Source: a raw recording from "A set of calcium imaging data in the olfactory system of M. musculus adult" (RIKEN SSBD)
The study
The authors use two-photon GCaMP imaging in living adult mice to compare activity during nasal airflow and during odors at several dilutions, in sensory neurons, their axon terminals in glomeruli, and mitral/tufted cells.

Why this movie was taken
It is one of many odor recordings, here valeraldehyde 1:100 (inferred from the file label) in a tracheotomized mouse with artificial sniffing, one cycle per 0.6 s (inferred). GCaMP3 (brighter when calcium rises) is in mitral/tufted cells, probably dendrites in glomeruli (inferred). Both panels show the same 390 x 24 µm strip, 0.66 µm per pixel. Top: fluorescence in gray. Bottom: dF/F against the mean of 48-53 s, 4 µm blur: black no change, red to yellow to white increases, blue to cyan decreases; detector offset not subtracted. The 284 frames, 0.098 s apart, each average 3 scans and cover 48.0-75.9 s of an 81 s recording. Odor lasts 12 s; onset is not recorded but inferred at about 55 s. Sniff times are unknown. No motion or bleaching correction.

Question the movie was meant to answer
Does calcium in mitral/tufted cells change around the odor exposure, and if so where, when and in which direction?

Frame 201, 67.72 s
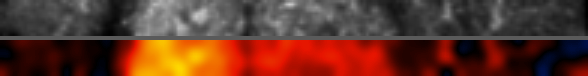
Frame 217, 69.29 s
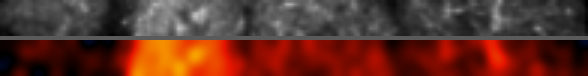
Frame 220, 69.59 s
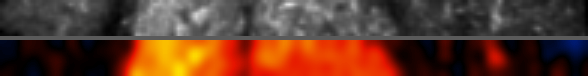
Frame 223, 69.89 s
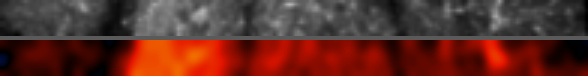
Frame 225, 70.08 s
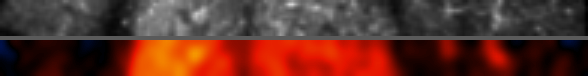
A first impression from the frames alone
Airflow-timed pulses are about twice as large after odor and ride on a raised level that barely decays. Seen: before odor the third swings by about 5% either side of baseline. After odor it peaks near 30-39% every 0.6 s, and its troughs stay above baseline to the end of the movie. The pulses have the pre-odor sniff phase, not the odor phase. The last 2 s show no shrinkage, while the second loses about half over the post-odor period. Inferred: odor experience left the airflow response amplified, through sensory adaptation after-effects, reduced presynaptic inhibition or raised tuft excitability. This would be a short-term memory of odor expressed in a mechanosensory rhythm.

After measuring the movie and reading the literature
Sniff-timed pulses stay larger after odor ends
In one patch of one mouse's smell center, the small brightness pulses that come at the presumed sniff rate are about two to seven times larger in the nine seconds filmed after an odor stops, with nearly the timing they had before it, in four of four recordings; leftover odor has not been ruled out as the cause.

The cause of this effect could not be tested: there is no blank-air trial, odor-detector trace or sniff record. What follows separates what is seen from that.

Before odor, the third glomerulus brightens slightly once per 0.6 s, the presumed artificial sniff. During odor its pulses move by 113-121 degrees in the cycle. Afterwards they return to within 1-18 degrees of their old timing but are much taller: 2.30 times in the main movie, and 7.57, 2.37 and 1.95 times in its three siblings. All 44 post-odor cycles in four movies exceed the largest pre-odor cycle of their own movie, in essentially every pixel of the glomerulus. Scan averaging trims both periods equally by 4%; drift, saturation and duplicated frames do not explain it. The first reader's observation holds, with corrections: level and pulses decay slowly, and pulses first collapse at the odor-to-air switch, then regrow over about three cycles. The second glomerulus also gains pulses, with too little pre-odor signal to compare timing in two of four trials.

The raised level need not be a separate process. Pulse size rises almost linearly with mean brightness over eight pre- and post-odor conditions (r=0.993), as expected if larger bursts overlap through a slow indicator (inference; summing of sniff responses is described in PMC3610170). A curved indicator response fits equally well, so part of the growth may be optical.

Two results go against a lasting change in the glomerulus. First, in four of four movies the first glomerulus's small post-odor pulses sit at its odor phase, at 9-15% of odor size: what lingering valeraldehyde would give. Second, the trial labelled 2 has the smallest pre-odor pulses and dimmest third glomerulus. That may be carry-over of a neural change, but also of contamination, in which case matching pre and post timing would prove little. In favor of a real change, the third glomerulus itself does not pulse at odor phase, and it dips before regrowing. The fourth glomerulus is not flat either: it grows briefly at 69-71 s, though never twofold.

I put lasting gain at about 40%, residual odor 35%, indicator nonlinearity alone 15%. 'Mechanosensory' is an assumption, and 'memory' is not shown: the excerpt ends nine seconds after odor.

Persistent post-odor activity in mitral/tufted glomeruli, longer with repeated odor, is published (PMC13066794). What I did not find is larger pulses at the pre-odor sniff phase. The probable source paper could not be opened and may contain it. Result: a robust observation in one glomerulus, a new case of a known aftereffect, cause open.

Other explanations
1. Residual valeraldehyde exciting sensitive glomeruli, about 35%. For: in 4 of 4 movies G1's small post-odor pulses sit at its ODOR phase (pre-to-post shift -71, -64, -59, -42 deg; pre-to-odor -51, -57, -52, -43), at about 9-15% of odor-pulse size, as lingering odor would give. Trial 2 has the smallest pre-odor G3 pulses, so the pre-odor pulses of trials 3-5 could be contamination, which weakens the phase match. No blank trials. Against, for G3: its post pulses are not at odor phase; the odor-phase component is only 0.02-0.28 of odor-pulse size against 2.1-7.7 times the pre pulse; G1 and G4 levels fall close to baseline in about 1 s; G3 dips and regrows. Low-dose phase of G3 was not measured.
2. Indicator nonlinearity alone, about 15%: an unchanged calcium rhythm on raised calcium looks larger. For: Hill-type fits (n 2.5-2.9) describe the data as well (R2 0.994-0.996 vs 0.985 linear). Against: needs a floor of 146-149, just under trial 2's resting 153; in trials 2 and 3 G2 pulses do not fall with its level. But errors are +/-4, and in trials 4 and 5 they end lower, so this evidence is weak. Some contribution likely.
3. Changed sniff strength, brain state, or other, about 7%. G4 transiently grows at 69-71 s (T4 13.4 to 19.6, T2 15.5 to 20.7) but G4 and G1 show no common 2x gain.
4. Processing or motion, below 3%. Averaging 3 scans cuts a 0.6 s rhythm by 4% equally before and after. Baseline normalisation cannot change a within-movie ratio; gamma was undone; black-level removal does not alter ratios of amplitudes. Drift about 1 display pixel, no duplicate frames, 0.03% saturated. Excerpting ends at 75.9 s, so how long the effect lasts is unknown.

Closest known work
NEAREST, opened in part: PMC13066794. Mouse mitral/tufted glomerular two-photon imaging; odor-specific activity outlasts odor by 10-15 s after single presentations and through a 55 s interval with repeats, with 'accumulating hysteresis' as a possible reason. Same: glomerular tuft signal altered after odor, possible carry-over. Differs: head-fixed passive mice, GCaMP6f; OFF patterns anticorrelate with ON, whereas G3 is excited in both; passages read do not resolve sniff phase. LEFT AS NEW: larger pulses at the pre-odor sniff phase in one glomerulus (G3). It cites Patterson et al. 2013 PNAS (odor afterimage), not opened.
PMC3610170 (opened in part): glomerular signals predicted by summing sniff-triggered averages; same summing idea, but during odor.
PMC7378796 (opened in part): sniff-locking without odor; no post-odor gain in what I read.
PMC12506969 (opened in part): airflow discrimination; no post-odor gain in what I read.
PMC5719977 (opened in part): background odor history; differs. PMC4585128, PMC8474650 (not opened, abstracts): habituation or adaptation.

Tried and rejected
Per-window frequency fits differed slightly, so phases were redone at a fixed 1.667 Hz. Exponential decay fits failed for trial 4, whose odor arrives about one sniff late. Fluorescence-law fits could not separate linear gain from indicator nonlinearity. Splitting post-odor pulses into pre-phase and odor-phase parts is poorly conditioned for G4, whose two phases lie 14-18 deg apart, and meaningless for G2 in trials 3 and 5, whose pre-odor pulses are near zero. My first draft said G1 barely changes; a check shows it moves to the odor phase, so that is withdrawn. PMC6596515 is not in the open collection; the last search was refused, none left.

